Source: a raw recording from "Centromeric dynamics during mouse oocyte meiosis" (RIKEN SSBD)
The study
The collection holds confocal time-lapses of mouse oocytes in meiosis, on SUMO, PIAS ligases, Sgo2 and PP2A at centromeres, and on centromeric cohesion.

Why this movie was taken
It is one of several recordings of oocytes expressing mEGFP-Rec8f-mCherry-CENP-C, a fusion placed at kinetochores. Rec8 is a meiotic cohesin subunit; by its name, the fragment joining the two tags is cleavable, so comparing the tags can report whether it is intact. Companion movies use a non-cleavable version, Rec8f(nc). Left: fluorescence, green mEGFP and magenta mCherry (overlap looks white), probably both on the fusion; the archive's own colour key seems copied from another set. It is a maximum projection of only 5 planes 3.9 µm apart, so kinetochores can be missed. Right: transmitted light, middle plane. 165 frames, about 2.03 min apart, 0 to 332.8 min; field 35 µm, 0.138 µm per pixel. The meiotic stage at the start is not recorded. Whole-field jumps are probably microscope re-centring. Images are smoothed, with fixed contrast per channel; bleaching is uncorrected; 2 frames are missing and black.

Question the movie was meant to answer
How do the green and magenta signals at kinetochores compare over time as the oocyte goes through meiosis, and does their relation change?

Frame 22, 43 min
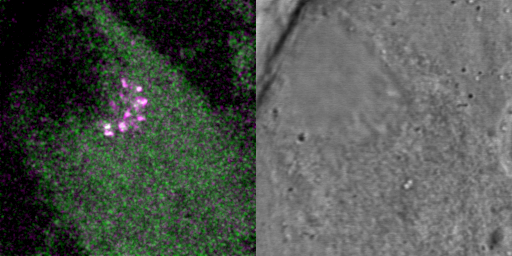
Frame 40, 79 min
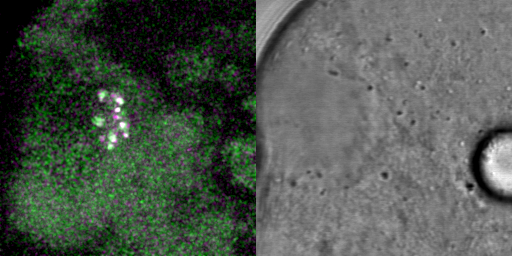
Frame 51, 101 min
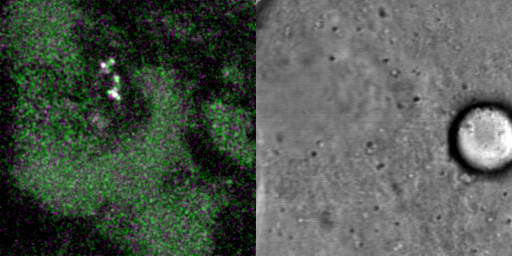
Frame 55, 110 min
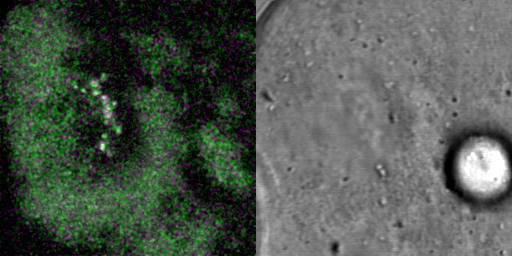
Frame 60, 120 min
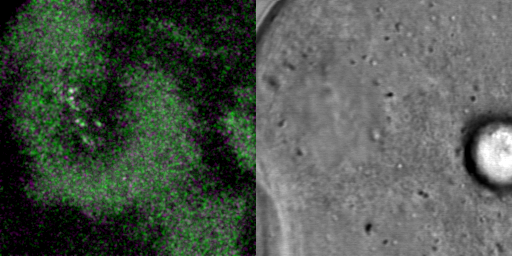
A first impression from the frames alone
Kinetochores regain mEGFP within about an hour of the anaphase loss. Seen: mCherry dominates the kinetochores until about 61 min. By 67-79 min most foci carry both tags and some are richer in mEGFP. Bleaching cannot reverse, so uncut fusion must be replacing or joining cut molecules. Inference: CENP-C sites exchange or accept new molecules during the meiosis I to II transition. mEGFP generally matures faster than mCherry, so mEGFP-rich foci could be freshly made fusion, which would make the reporter a crude age timer. This also limits the reporter: once reloading is fast, slow cutting in metaphase II would be hidden.

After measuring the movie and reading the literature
Cut kinetochore reporter appears replaced by whole reporter
In four of four mouse eggs filmed, a two-coloured marker at the chromosomes' attachment sites lost green relative to magenta at the first division and regained the balance within about an hour and a half, most simply because whole marker molecules replaced the cut ones.

Untested first: nobody bleached, photoconverted or blocked synthesis here, so replacement is inferred. The anaphase control is one oocyte.

When a mouse oocyte enters anaphase I, separase cuts the Rec8 piece of this reporter. Green leaves; magenta, fused to CENP-C, stays. The first reader saw green return, and it does. In the main movie the green/magenta ratio falls from 1.20 to 0.44 as homologs part (frames 10-25) and is 1.03 by frames 46-50. Four of four cleavable oocytes lose and regain the ratio, reaching half-recovery 49-59 min after the drop. The one dividing non-cleavable oocyte shows no dip.

Magenta is clipped in most main-movie spots. I therefore measured only unclipped pixels: the fall and return remain in all four. The first reader's refutation test, recovery without any green rise, fails in three of four: green goes 0.41 to 0.93 of its starting value in the main movie, 0.27 to 0.69 in L5 and 0.27 to 0.67 in L12. L10 goes the other way: its dip is shallow (0.75), green barely moves (0.59 to 0.64) and magenta falls. L12 was partly out of focus at its minimum. In the main movie green itself declines later, while the ratio holds.

Cut molecules cannot be rejoined, so uncut reporter most likely arrives. If it merely joined the cut ones, magenta would have to rise about 5- to 13-fold; it changed 0.77- to 1.23-fold. The dividing non-cleavable oocyte loses about half its magenta by bleaching or spreading, too little to close that gap. It also means that the main oocyte's magenta loss is not in itself evidence of turnover. Rebinding of the freed green fragment would look identical; I doubt it only because the fragment lacks CENP-C.

Could processing produce this? Five sparse planes, maximum projection, smoothing and display clipping distort absolute values, and may explain part of L12 and L10. They act on the non-cleavable movies too, where the dip is absent.

Three parts of the original reading are unsupported: new synthesis, since cytoplasm carries both colours throughout; the age timer, since cytoplasm and non-cleavable reporter also drift greener; and onset after anaphase, since active separase could mask constant exchange. Its practical warning stands as an inference: slow later cutting could be hidden.

The nearest opened paper, PMC8942963, shows CENP-C mobile in interphase and more fixed in mitosis in chicken cells; PMC10721191 shows exchange in fly oocyte prophase. What may be new is exchange between the mouse meiotic divisions, but the likely source, Ding et al. 2018, could not be read.

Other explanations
1. Green Rec8 fragment rebinding. For: it predicts the same ratio and flat mCherry, so the mass-balance test does not exclude it. Against: the fragment lacks CENP-C, and it does leave at anaphase; both are design or prior arguments. About 10%.
2. Net addition on retained cut molecules as main cause. Against: required 5- to 13-fold mCherry rise not seen in 4 of 4. About 5%; a minor share is possible.
3. Fading or selective loss of mCherry only. For: L10 fits it. Against: green rises in 3 of 4, and the dividing non-cleavable oocyte loses about half its mCherry with no comparable ratio change. About 7%.
4. Focus, compaction, projection, clipping or display. For: L12 partly defocused at its minimum; clipping heavy. Against: unclipped pixels give the same result, and compaction in the non-cleavable oocyte gives no dip. About 3%.
5. Other or mixed causes, about 5%.
Age timer (green-rich foci are younger): not supported. Cytoplasm drifts greener (1.55 to about 1.75) and the non-cleavable fusion overshoots to 1.22, so differential bleaching or maturation cannot be told apart.
Constant exchange masked by separase versus exchange switched on after anaphase: not separable.

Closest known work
Nearest: PMC8942963 (opened, passages read). FRAP in chicken DT40 cells: CENP-C highly mobile in interphase, less so in mitosis; cites the same for human CENP-C. Same: CENP-C exchanges at centromeres depending on cell-cycle state. Differs: somatic cells, endogenous tag, direct bleaching.
PMC10721191 (opened, passages read): CENP-C exchange in Drosophila oocyte prophase. Same: oocyte, replacement from cytoplasm. Differs: stage and species.
PMC12436617 (opened, passages read): chromosome-targeted Scc1 sensor in mouse oocytes loses YFP at anaphase I. Same: cleavage. Differs: targeting; no recovery described in those passages.
PMC12017502 (opened, passages read): H2B-based Scc1 and Rec8 sensors in mouse oocytes. Differs: histone-bound; no recovery described in those passages.
PMC9656630 (opened, passages read): review; separase is inactivated again before meiosis II.
PMC8629431 (opened, passages read) and PMC8013787 (opened, no match for sensor or CENP-C): Rec8 cleavage and deprotection; no such reporter found.
PMC13679647 (abstract only): CENP-A loss affects CENP-C stability in mouse oocytes.
Left as new: the return between the mouse meiotic divisions, and its timing in four oocytes, subject to the unread source paper.

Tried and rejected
- Exponential fits failed or had wide intervals; only half-times are reported.
- The mCherry fall as evidence of cut molecules leaving: rejected, because the dividing non-cleavable oocyte falls equally.
- Integrated mCherry: rejected, because detected area and focus change.
- Two-pool cut amounts from clipped cores (96, 68, 30, 5 in main; 37, 36, 6, 17, -11 in L12): scatter of roughly 15 units and negative values, so replaced by unclipped-pixel mass balance.
- Second kinetochore set, L5: ratio 1.06 at fr 56 against 0.18-0.54 at fr 26-32, but identity is uncertain after a frame gap. Main movie: 2-6 spots, no continuous track. Not used.
- Non-cleavable 160212 L2 and 160224 L3 were not opened (limit reached).

